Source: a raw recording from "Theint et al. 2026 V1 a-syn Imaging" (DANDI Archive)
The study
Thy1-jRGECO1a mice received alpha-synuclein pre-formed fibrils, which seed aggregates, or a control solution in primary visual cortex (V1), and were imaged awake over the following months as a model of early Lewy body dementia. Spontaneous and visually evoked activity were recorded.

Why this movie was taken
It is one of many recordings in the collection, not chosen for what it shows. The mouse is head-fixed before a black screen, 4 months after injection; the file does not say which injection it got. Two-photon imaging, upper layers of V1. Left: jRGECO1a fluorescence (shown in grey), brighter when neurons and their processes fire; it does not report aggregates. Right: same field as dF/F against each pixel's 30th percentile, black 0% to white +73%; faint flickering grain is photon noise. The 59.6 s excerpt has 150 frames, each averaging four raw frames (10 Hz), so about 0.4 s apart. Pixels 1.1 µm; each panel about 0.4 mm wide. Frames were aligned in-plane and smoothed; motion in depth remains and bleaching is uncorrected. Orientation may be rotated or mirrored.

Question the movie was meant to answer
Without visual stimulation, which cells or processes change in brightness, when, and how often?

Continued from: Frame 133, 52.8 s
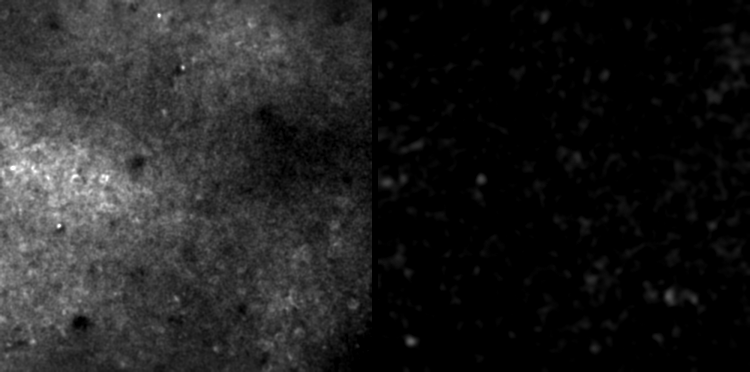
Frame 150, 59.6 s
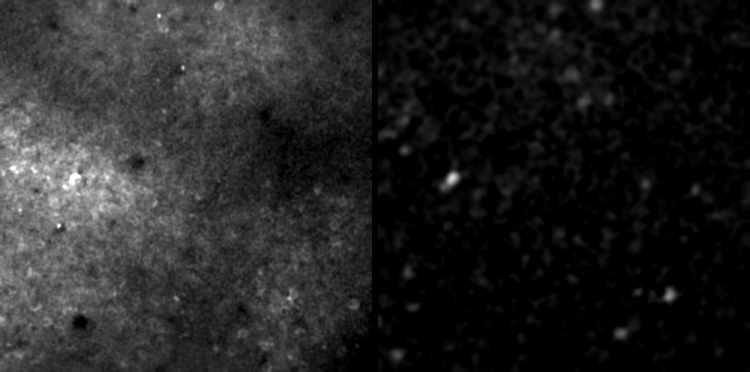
Small groups of neurons keep succeeding one another, so the circuit ends this excerpt as it began, with changing small sets rather than one lasting population burst. A lower-right cluster fires first: one soma jumps at 53.2 s and fades, a neighbour below it peaks at 53.6 s and a third is raised in both frames, a local group separated by fractions of a second. At 55.2 s left-central, lower-left and lower-right somata stand out together while the upper neuropil stays low. One lower-left soma peaks at 55.6 s and is dimmer at 56.0 s, compatible with calcium clearance, as left-edge and upper-left cells peak. At 57.6 s another set fires, including a top-edge soma and a left-hand one. The neuropil shows only small rises near 57.2 and 59.2 s.

Two left-central neighbours seem to alternate: one is bright at 55.2 and 57.2 s, the other strongest at 59.2-59.6 s, when it is again a brightened crescent. Spiking explains this more simply than refocusing. A lower-right soma is raised at 53.2-53.6 s, weakly at 55.2 s and again at 59.6 s, probably by repeated bursts. Nothing here reveals the injection.

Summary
V1 upper-layer neurons excite one another and receive thalamic, long-range and arousal-related input, so they fire even before a black screen. Spikes admit calcium, which brightens jRGECO1a; neuropil pools the signal of many dendrites and axons. In Thy1-jRGECO1a V1 the signal halves within about 110-180 ms (PMC6181368), so a burst can vanish between frames 0.4 s apart. Throughout, small, changing sets of somata brightened, typically about five of some 260 tracked. Clear bouts include a lower-right soma (25.6-26.8 s), an upper-right one (28.8-30.0 s), a left-edge one (42.0-43.2 s) and a lower-central one (45.6-48.0 s). A lower-left soma was raised repeatedly between 3.2 and 12.0 s.

Two moments stand out as probable network events: at 3.2-3.6 s and 20.4 s roughly 20 to 30 somata and the neuropil rose together, more than chance overlap would give by the main measure. Bright, probably non-responsive puncta dimmed at both, so the tissue moved too; movement with arousal could explain both, but neither was recorded. Longer or smaller group episodes, near 31.6-33.2, 40.0, 48.8 and 51.2 s, came with steady landmarks. The neuropil collapses near 28.0, 34.8, 41.2 and 45.2 s also came with steady landmarks, so they are better read as falls in pooled input.

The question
Partly. Scattered somata change, and most elevations last one or two frames (0.4-0.8 s). Neuropil changes across the field in waves from under a second to a few seconds. Different cells dominate at 0.0, 19.2, 24.8 and 59.6 s; almost everything is near or below baseline at 28.0, 41.2 and 45.2 s. Each detected site shows a median of about two elevations in the minute, but that depends on the threshold and counts only sites that were active at all. Depth motion clouds the counts near 3.2, 7.2 and 19.6-20.8 s, and slightly at 44.4 s. Single dendrites and axons were not followed, elevations are not spike counts, and nothing identifies the injection.

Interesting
1. Network events and tissue motion coincide at 3.2 and 20.4 s. The mouse may have moved, shifting the brain and raising arousal at once, or focus may have exaggerated the recruitment. Confidence that firing rose is moderate; confidence in the cause is low. A static second fluorophore with pupil and running records would separate these.

2. Somata and neuropil tend to rise together (correlation about 0.4-0.6 outside the motion episodes), yet single cells break the rule: an upper-right cell brightens as neuropil falls at 34.8 s, and a lower-left one does so at 38.8 s. Neuropil may carry shared input from outside the field while some cells follow local drive. Confidence in the exceptions is moderate, in the cause low. Axonal imaging with behaviour records would test it.

3. A left-central and a lower-left soma fire together at 36.4-36.8 s and again at 39.6-40.0 s, more closely than shuffled timing predicts. They might belong to one ensemble or simply follow the pooled drive; confidence is low, because the pair was picked after the fact. Longer recordings and single-cell photostimulation could show whether they are connected.

